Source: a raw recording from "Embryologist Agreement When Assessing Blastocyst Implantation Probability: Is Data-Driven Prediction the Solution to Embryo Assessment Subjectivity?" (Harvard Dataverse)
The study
The deposit holds 143 time-lapse recordings, each of one human IVF embryo. Its spreadsheets show that embryologists and a model graded the videos for implantation probability, and that three embryologists gave morphology scores. There are no treatment or control groups. This embryo's grades and outcome are not given.

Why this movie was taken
It is one recording of the collection, not chosen for what it shows, and may be uneventful. One living embryo sits in a round microwell of a time-lapse incubator (EmbryoScope-type, inferred). Grey is label-free transmitted light at a single focal plane, so out-of-focus parts may be unclear; no marker is used. The large ring is the well wall. There are 466 frames about 15 min apart, slightly uneven, from 0.8 to 117.4 h on the instrument's clock (zero inferred to be insemination): frame 100 = 25.6 h, 200 = 50.6 h, 300 = 75.8 h, 400 = 100.9 h. No treatment is recorded; insemination method, culture conditions and pixel size are unknown. The compressed video was shrunk to 360 px with corner labels blanked, fixed contrast and no registration. Abrupt whole-field changes in position, focus or brightness are probably from the instrument or handling.

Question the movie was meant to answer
How does this embryo's appearance change over the recorded time, and what could an observer use to grade it?

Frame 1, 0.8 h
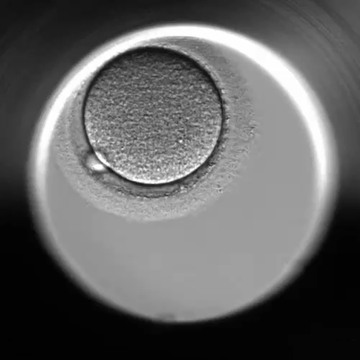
This is a single human egg at the very start of development, still one large cell packed with maternal mRNA, proteins, mitochondria and organelles that must run the first divisions before the embryo's own genome takes over, around the four- to eight-cell stage in other work. The glycoprotein zona pellucida forms the broad, finely textured coat around it. The small refractile body pressed against the egg in the narrow space beneath the zona is probably the first polar body, which would mean the egg has finished meiosis I and was mature.

Normally a sperm triggers calcium oscillations that release the egg from metaphase II arrest; it then expels a second polar body, forms two pronuclei, cleaves, compacts and builds a blastocyst. The recording follows one embryo to see which of these steps it reaches, when and how evenly, since timing, symmetry, fragmentation and blastocyst form are what graders use.

At present the cell is round with a smooth cortex and evenly granular cytoplasm, and neither pronuclei nor a clear second polar body is visible. That fits an egg before or just after activation, so fertilization cannot yet be confirmed. Cumulus cells are already gone, which this early suggests stripping for sperm injection, though the method is unrecorded.

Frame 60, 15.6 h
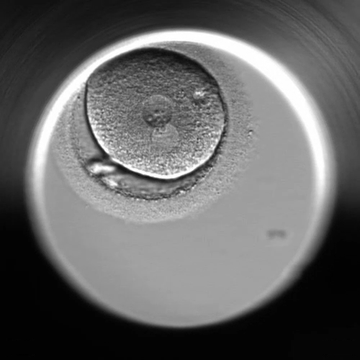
The egg has been activated and is now a zygote with two pronuclei, the first solid sign of normal fertilization. Between 3.3 and 3.8 h a cluster of refractile vesicles appears in the space beneath the zona, some way round from the first polar body, and the cortex beside it flattens. By 6.6 h the cluster has gathered into a body next to the first. The timing fits expulsion of the second polar body as meiosis II finishes, though a fragment could look similar.

One pronucleus is a faint spot at 6.6 h and a small round nucleus by about 7.6 h; both are distinct by 10.6 h as nuclear envelopes form around the parental chromosome sets. They enlarge, probably through import of maternal proteins, and move from separate positions into contact near the cell centre by 15.6 h. In other work, dynein carries them along microtubules of the sperm aster. Their nucleolar precursor bodies gather on the facing sides, where chromatin also tends to cluster before the first mitosis. DNA replication is probably under way.

The zygote has become less round and the space near the polar bodies has widened, suggesting cortical remodelling and perhaps slight shrinkage. A refractile inclusion appears near the opposite cortex at about 14 h and is of uncertain nature.

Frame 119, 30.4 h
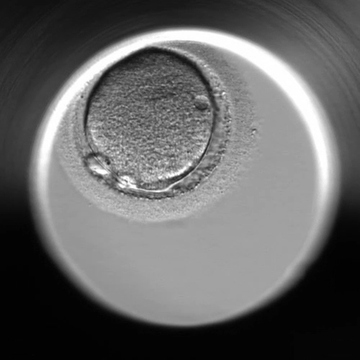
The zygote has entered its first mitosis. Both pronuclei are still in contact at 28.6 h and gone by 28.9 h, so their envelopes broke down within one 15-minute step, probably as maternal CDK1–cyclin B activity rose. Before that they enlarged during a long wait and kept their nucleolar precursor bodies at the shared border. In other work on human zygotes, poor clustering of chromosomes at that interface can leave some lagging, and spindles that stay dual and fail to unite the parental sets tend to give multinucleated two-cell embryos (PMC11199590). The spindle is invisible here.

The cortex changes with the nucleus. The cell had already drawn away from the zona on one flank by 27.9 h; as the pronuclei vanish its outline turns angular and it bulges toward the polar bodies, with thin membrane contours there through 30.4 h. Actomyosin tension before cytokinesis is a likely cause, but no furrow is visible.

The inclusion is drawn out of shape just before breakdown, then settles as a smooth sphere closer to the cortex. Because it lacks visible nucleolar precursors and outlasts the pronuclei, it is probably a vacuole rather than a third pronucleus. Breakdown averaged 24.8 ± 2.6 h in one series of transferred blastocysts (PMC4074839), so a grader would call this zygote slow.

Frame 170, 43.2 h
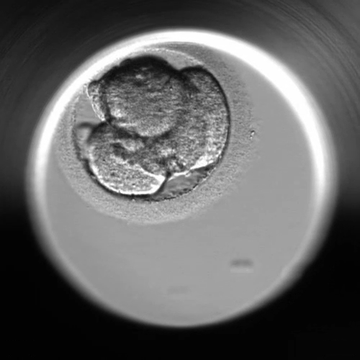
The embryo completes its first cleavage and enters its second round. A furrow cuts in from one flank between 30.9 and 31.6 h, about two hours after the pronuclei broke down, and leaves two overlapping blastomeres; an actomyosin ring normally drives such furrowing. Small blebs collect where the furrow closes. The deep cleft and lobed outline of the next few hours are the two new cells turning and reshaping against each other, since both outlines can already be traced. They settle into broad, rounded blastomeres by 36.9 h, although overlap in one focal plane exaggerates their unevenness.

The pair then stays quiet until about 40 h, while the cells are probably replicating DNA largely on maternal supplies; nuclei are not clear. They shift and bleb at their margins from about 40.5 h, and between 42.7 and 42.9 h both change shape together, so the two divisions are nearly synchronous. By 43.2 h at least three unequal blastomeres are visible, and a fourth is probably partly hidden. Small protrusions suggest blebbing or mild fragmentation, though some may be polar bodies.

The inclusion, still seen at 32.4 h, outlasted pronuclear breakdown, which further supports a vacuole. Graders would note a somewhat late first cleavage (mean 27.2 h in one series, PMC4074839), a second cycle of about 11.5 h, and uneven cells.

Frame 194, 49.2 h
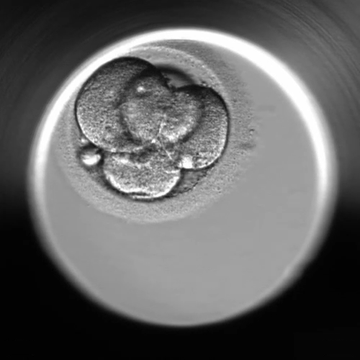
The embryo completes its second round of cleavage and settles at four cells. By 43.4–43.7 h four blastomeres can be traced: an upper one, a central one lying over it, and right and lower cells parted by a clean cleft. Both daughter pairs therefore separated within about an hour, a synchrony graders favour.

The cells then spread onto one another. From 44.2 to 44.7 h the cleft between the right and lower cells becomes shallow and their border hard to see, so the pair looks continuous; the cleft is back by about 46.2 h and a membrane line marks it at 49.2 h. This is probably contact changing as the cortex relaxes after cytokinesis and the cells turn, rather than a delayed division, although brief partial rejoining cannot be excluded in one plane. Most reshaping ends by 46.2 h, as expected when interphase begins, though no nuclei are clear. One cell lies over the others out of focus, suggesting a roughly tetrahedral packing, which in other work gives each blastomere more contacts than a flat arrangement.

The blebbed margins have smoothed, leaving a stable refractile sphere, either a polar body or a fragment, and a smaller bright body between the right and lower cells. A grader would record a four-cell time near 43.7 h, later than the 40.0 ± 5.4 h mean of one series but within its spread (PMC4074839), with low fragmentation and somewhat uneven cells.

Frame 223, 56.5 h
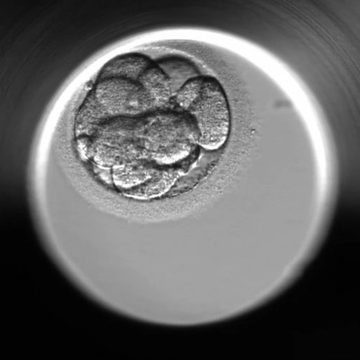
The embryo pauses as a four-cell embryo, then enters its third round of cleavage about 12 hours after the second. From 49.2 to 54.0 h the blastomeres keep nearly the same outlines, consistent with interphase, when each probably copies its DNA. By 54.5 h the lower cell's contour becomes rounder and more complete, possibly mitotic rounding as its cortex stiffens, and it is the first to divide: new borders cross it at 55.7 h while the other three still look whole.

The other cells follow in one 15-minute step between 56.2 and 56.5 h. The upper-left blastomere gives way to smaller overlapping profiles, the right cell narrows, and a two-lobed central mass may be a cell in cytokinesis or two touching daughters. Roughly six to eight cells seem likely, but overlap prevents a firm count, and some small profiles could be fragments. The refractile sphere is momentarily hidden by the moving cells.

One cell thus leads by under an hour and the rest divide almost together. Such synchrony is usually favoured by graders, and the first of these divisions is only modestly later than the 52 h mean for five cells in one series (PMC4074839). In other work, major genome activation occurs around now; it cannot be seen here.

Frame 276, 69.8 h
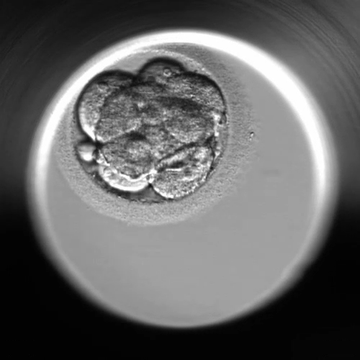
The embryo finishes its third cleavage burst, pauses at about eight cells, then slowly rearranges. The division movements die away between 56.5 and 58.7 h, as the two-lobed central mass and its neighbours settle into a cluster of broad, rounded blastomeres with a few small bodies on one flank. Little changes through 65 h, as expected in interphase, when the cells would be copying DNA and relying increasingly on their own transcripts.

From about 66 h the centre opens gradually: small gaps and new-looking borders appear between the inner cells, and the lower-right cell shows a sharp oblique edge by 69.8 h. Each earlier division altered the embryo abruptly within one or two frames, whereas here movement only creeps upward without a burst. The cells are therefore more likely shifting and changing contacts than dividing; because the top cell also gains texture, a small rotation or focus change could contribute.

Deep notches still separate the outer cells, so E-cadherin-based compaction is not yet evident. The refractile sphere is visible at the margin again from 56.7 h, so it had been hidden or displaced rather than lost. A day-3 grader would probably record roughly eight cells, low fragmentation and some unevenness, with overlap preventing an exact count.

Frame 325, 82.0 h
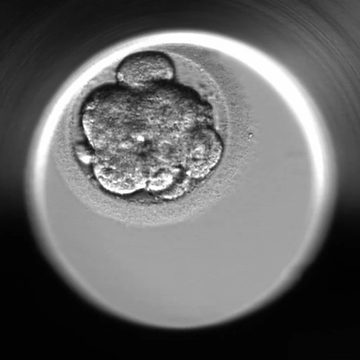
The embryo passes from a fourth round of cleavage into compaction. The eight-cell arrangement drifts slowly until 71.8 h, then shifts abruptly: by 72.0 h the lower-left cell has narrowed, a gap opens beneath the centre, and the pale out-of-focus crescent below splits into two bodies. One early division or a sudden change of contact could explain this. The embryo then holds clear borders and central gaps through 76.5 h.

The main round follows between 76.8 and 79.1 h, about 20 hours after the third. A large rounded cell stands out near the refractile sphere at 76.8 h, smaller profiles appear on the opposite flank by 77.3 h, and others along the lower margin by 79 h, taking the embryo well beyond eight cells. Cells divide over about two hours, less tightly than before.

Between 80.0 and 82.0 h most internal borders fade and the main mass draws away from the zona on its upper flank. In other work, E-cadherin adhesion and cortical actomyosin tension flatten cells together in this way, preparing for separation of inner cells from outer trophectoderm precursors; some loss of borders here may reflect focus.

Compaction is incomplete: the top cell, drawn almost flush by 81.3 h, pops out as a rounded blastomere within half an hour, and smaller cells or fragments stay distinct below. Sudden rounding could mean mitosis, or a cell squeezed out of the contracting mass. Graders would note compaction starting at a fairly usual time, but only partially.

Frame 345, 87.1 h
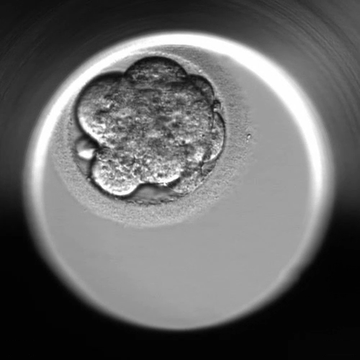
The embryo draws its protruding top blastomere into the compacting mass, then partly loosens again. At 82.0 h that cell sits on a narrow neck; by 83.8 h it is a low cap on a broad base, its borders blending with its neighbours. Such spreading of contact fits cortical actomyosin tension pulling cells together while E-cadherin holds the junctions, and argues against the earlier idea that this cell was being excluded.

From 84.6 h the outer cells bulge again: the top cell domes while keeping its wider base, and notches deepen beside it, near the refractile sphere and along the lower margin by 87.1 h. Cells may be softening or rounding for another division, but no cleavage is clear. Internal borders stay indistinct, so adhesion probably persists.

On the right flank, cells or fragments remain separate, thinned between the mass and the zona. A grader would call this a partly compacted morula with possible excluded material and no cavity yet.

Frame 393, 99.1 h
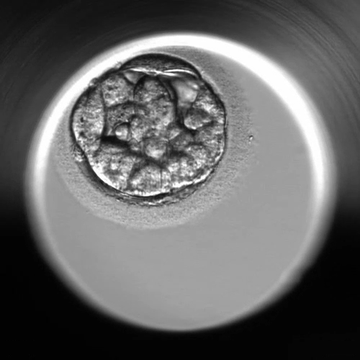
The embryo completes compaction, divides again, then begins to cavitate. At 88.6 h the lower-left outer cell is pinched into two lobes, a probable division, and by 91.1 h it and the other lobes are drawn into one rounded mass with a widened gap beneath the zona, so the earlier loosening was temporary. Strong cortical tension and adhesion probably drove this, with a few small fragments left outside.

Cell outlines return from 93.1 h. Between 94.9 and 96.3 h the embryo then makes one of its largest rearrangements: a big outer cell rounds up on the left flank by 95.1 h, and by 95.6 h the top cap has abruptly narrowed while pale domes swell beside it, out of the focal plane. This is probably a fifth round of division in which the cap cell divides too; rounding mitotic cells would explain why the smooth surface becomes lobed again.

Clefts widen from about 97 h, first under the cap, and at 99.1 h clear spaces separate cells, with the cap stretched thin over the largest. That supports its incorporation, probably as trophectoderm. The embryo now nearly fills the zona, squeezing the refractile sphere, which fits fluid accumulation rather than simple loosening. In other work, outer cells seal with tight junctions and pump sodium inward; water follows, opening small lumens that merge into a blastocoel. Graders would call this an early cavitating embryo at fairly usual timing; no distinct inner cell mass is identifiable yet.

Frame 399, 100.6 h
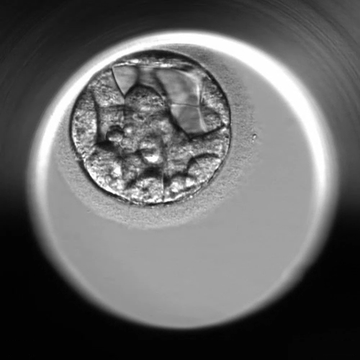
The embryo is expanding its first cavity, so the spaces seen at 99.1 h were early blastocoel fluid rather than loosening cells. The large pocket beneath the top cell pushes down the right flank from 99.3 h and roughly doubles in visible area by 100.6 h, while the smaller pocket beside it opens more gradually. Sodium pumping with water following, behind sealed junctions, is the probable driver; pressure also separates weaker cell contacts.

The top cell flattens further into a thin sheet, as expected of stretching trophectoderm. The embryo widens slightly and rounds up against the zona by 100.6 h, flattening its lobed left margin and squeezing the refractile sphere out of clear view. A fine line crossing the large pocket from about 99.8 h is probably a trophectoderm border or a cell bridge.

The central cells stay joined as a domed mass projecting into the fluid. They could contribute to an inner cell mass, but its identity is unsettled. A grader would call this an early blastocyst.

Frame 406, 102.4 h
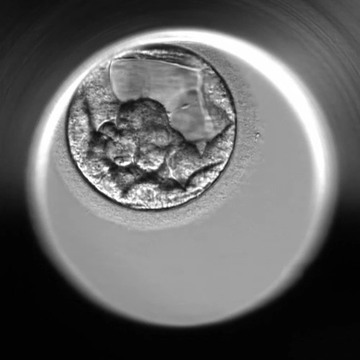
The embryo merges its separate fluid pockets into one larger blastocoel. Until 101.1 h a stalk of tissue still ties the central mass to the stretched top cell; by 101.6 h it has gone and fluid runs continuously across the top. The central mass keeps a pointed tip, then draws back and rounds into a low dome by 102.4 h. This recoil suggests rising fluid pressure had held the contact under tension until it gave way, after which cortical tension and cell adhesion pulled the freed cells together.

The fine line across the right pocket also shortens to a tilted remnant by 101.6 h, favouring a cell bridge over a trophectoderm border, though part may be out of focus. The embryo widens by roughly 6–7% and its edge becomes rounder against the zona, so fluid entry probably continues.

Cells below the dome also regroup into rounder profiles, and a new notch opens on the right. The dome is now a better inner cell mass candidate, but it is not yet a clearly separate group. A grader would note an expanding blastocyst whose lower wall is still thick and irregular.

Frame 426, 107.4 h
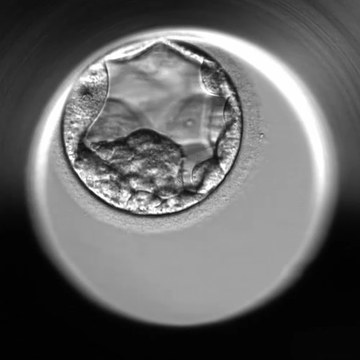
The embryo keeps pumping fluid into its blastocoel, now one large cavity, while its wall begins to become a multicellular trophectoderm. The cap cell forms a shallow central cleft at 104.1 h, bulges as two domes at 104.4 h and becomes two crescents meeting at a point by 104.9 h, so it probably divided; both crescents then flatten. A wall cell on the right also rounds up, and a deep notch separates it from its lower neighbour by 105.6 h, possibly another division.

Expansion is interrupted just as the cap divides. The embryo widens by about 4–5% until 104.1 h, then loses roughly 6% of its width within half an hour, a partial collapse in which the zona visibly thickens again. It recovers slowly, passing its earlier width by about 107 h and ending some 6% wider than it began. In mouse blastocysts, mitotic rounding can loosen tight junctions and leak fluid; the close timing fits that here, although a contraction of the wall would look the same and one coincidence does not prove the cause.

The dome settles into a broad mound, and fluid opens a cleft between it and the right wall by 107.4 h, strengthening its case as inner cell mass. A grader would note an expanding blastocyst with few, large trophectoderm cells in this plane.

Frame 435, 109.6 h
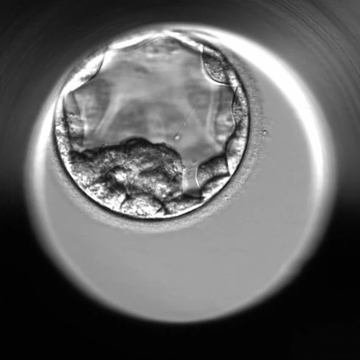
The blastocyst adds cells to its trophectoderm while it continues to inflate. The large, thick wall cell on the left flank divides: it is whole at 107.6 h, with a dark central patch that may be its mitotic apparatus, and by 107.9 h two cells meet there at a sharp inward notch. Both daughters then flatten against the zona. Out-of-focus wall cells behind the cavity also resolve into more, narrower profiles between 107.4 and 108.1 h, so some of them may have divided too.

The embryo widens by roughly 8–9% without a visible dip, and the zona thins further. Any leak during this division was therefore too small or brief to register, so not every wall division costs the blastocyst fluid; whether one does may depend on where the dividing cell sits and how well its junctions hold.

The inner cell mass candidate stays cohesive and broad, keeping its cleft from the right wall. A fine oblique strand across the top of that cleft is no longer visible at 109.6 h; it may have broken under stretch or moved out of focus. A grader would note a more cellular trophectoderm.

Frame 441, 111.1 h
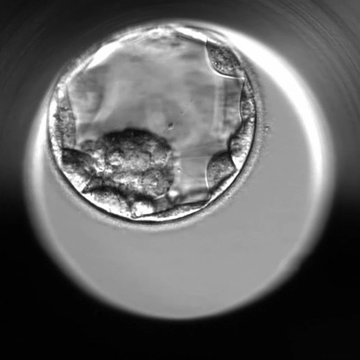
The inner cell mass draws together into a compact cluster and becomes distinct from the trophectoderm beneath it. At 109.6 h it is a broad mound blending into the left wall. From 110.1 h a border opens along its lower left side, the wall cells there round into separate domes by 110.4–110.6 h, and the mass is about a quarter narrower and taller in outline by 111.1 h, with rounded cells visible inside. Stronger adhesion and cortical tension among inner cells probably drive this, while the stretching wall pulls its own cells outward; a few small cells still bridge the left side.

The embryo widens by another 6%, the upper-left wall cell flattens, and a lower wall cell thins along the right base. Fine strands spanning the right cleft are clear from 110.6 h, so the inner cells remain tethered to the wall there by thin contacts, as expected when neighbouring cells are pulled apart faster than their last junctions let go.

A grader could now score a well-defined, fairly compact inner cell mass in an expanded blastocyst, with trophectoderm cells still uneven.

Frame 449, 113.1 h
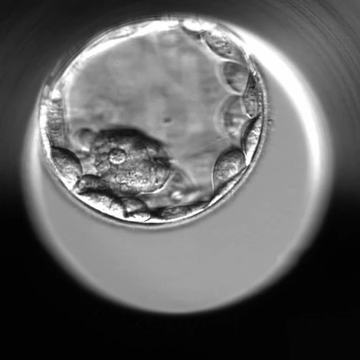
The blastocyst keeps inflating while its trophectoderm gains cells and the inner cell mass pulls further free of the wall. The embryo widens by another 7% or so and the zona thins, so fluid pumping still outpaces any leak. On the upper right wall, one long smooth border at 112.4 h is replaced by two domed cells by 112.9 h, which persist. That speed fits a wall cell dividing, though both are slightly out of focus. The thick cell above them flattens, as expected under stretch.

The inner cell mass rounds up by 112.1 h as a gap opens toward the left wall cell, then relaxes into a lower, slanted shape by 113.1 h, so its compaction fluctuates. Small cells still link its base to the wall, and a fine strand still crosses the right cleft.

A small sphere within the mass, clearest at 113.1 h, could be a vacuole, a rounded cell or an apoptotic body; other work finds some cell death in normal blastocysts. A grader would note a more cellular but uneven trophectoderm.

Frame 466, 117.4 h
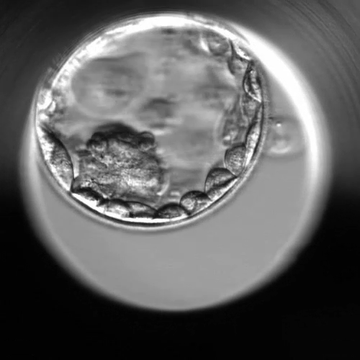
The blastocyst multiplies its trophectoderm while its expansion becomes stop-and-go, and it probably begins to hatch. It keeps swelling at first, reaching about 5% above its 113.1 h width by 115.1 h. Then, in one 15-minute step, it loses about 4% of its width as the large lower-right wall cell goes from whole at 115.1 h to two cells at 115.4 h. It refills by 116.9 h and shrinks by about 3% again at 117.4 h, when a broad basal cell is giving way to smaller domes. The small net gain therefore hides continued pumping offset by brief losses. Leaky junctions around dividing cells could cause them, but contraction of the wall or outflow through a gap in the zona remain possible.

The wall cell above also becomes a rounded pair by 115.9 h, and the left wall cell rounds as a smaller cell appears beneath it, then flattens. These divisions spread the stretched wall over more cells.

From about 114.6–115 h a faint, out-of-focus vesicle grows outside the thinned right zona, before the first of these losses. It is probably trophectoderm herniating through a gap, though an extruded bleb is possible.

The inner cell mass becomes taller and narrower, with several small spheres along its edge; these favour rounded cells or apoptotic bodies over the earlier single-vacuole option. A grader would record an expanded, possibly early hatching blastocyst with a distinct inner cell mass and more cellular trophectoderm.

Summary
A fertilized egg first divides its stored cytoplasm without growing, then its cells adhere, seal and pump fluid to build a blastocyst. Here, a probable second polar body appeared by 3.8 h, two pronuclei were distinct by 10.6 h, met by 15.6 h and disappeared between 28.6 and 28.9 h. Cleavage produced two cells by 31.6 h, four by 43.7 h and about eight by 57–59 h, with little fragmentation. A fourth round ran from 76.8 to 79.1 h and a probable fifth around 95–96 h. From 80 h, cell borders faded and the mass contracted, probably through E-cadherin adhesion and actomyosin tension; it loosened by 87.1 h, became smooth by 91.1 h and turned lobed again as cells divided.

Fluid pockets opened from about 97 h, were clear at 99.1 h and merged by 101.6 h. Sodium pumping by sealed outer cells probably drove this, as in other embryos. Expansion stretched the trophectoderm and thinned the zona while wall cells divided, with brief contractions at 104.1–104.6, 115.1–115.4 and 117.4 h. The inner cell mass became a distinct cluster by 111.1 h. By 117.4 h the embryo was an expanded blastocyst, about 1.6 times as wide as the egg, possibly starting to hatch.

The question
The movie answers the descriptive question clearly and the grading question partly. The embryo changes from one cell (0.8 h) to four uneven blastomeres (49.2 h), a lobed morula (87.1 h), a one-cavity blastocyst (107.4 h) and an expanded one (117.4 h). An observer could grade two-pronuclear fertilization (10.6–28.6 h), cleavage timing, synchrony, symmetry and fragmentation (31–79 h), compaction (80–91 h), cavitation (97–102 h), then expansion, inner cell mass compactness and trophectoderm cell number (111–117 h).

Overlap in one focal plane prevents exact cell counts, especially after four cells. Neither chromosomes nor implantation can be judged, and one embryo cannot show which feature predicts outcome.

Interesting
First, pronuclei were visible by about 7.6 h, yet their breakdown came some 4 h later than the mean of one series of transferred blastocysts (24.8 h, PMC4074839). The lag stayed near 4 h at two, four and five cells, then vanished: the embryo completed its third round promptly and cavitated about as early as those embryos. The delay therefore belongs to the first cell cycle rather than to slow development throughout; a prolonged first G2 or a repair checkpoint could cause it. I am fairly sure of the timing, assuming the clock starts at insemination, not of the cause. Comparing stage intervals across the 143 recordings, and imaging DNA replication and damage markers in donated zygotes, would test it.

Second, the embryo loosened or shrank around several divisions: the morula became lobed in the 95–96 h rearrangement, and the blastocyst lost about 6% of its width as its cap cell divided and about 4% as another wall cell did, though one wall division at 107.9 h cost nothing. Mitotic rounding opening junctions could explain this, as could fluctuating cortical tension; I am confident of the shape changes only. Live imaging of myosin, junction proteins and chromosomes in research embryos would separate them.

Third, a vesicle appeared outside the zona from about 115 h. It may be herniating trophectoderm, with moderate confidence, or an extruded bleb. Focal stacks, longer recording and nuclear staining could distinguish them; laboratory records could reveal an artificial zona opening.

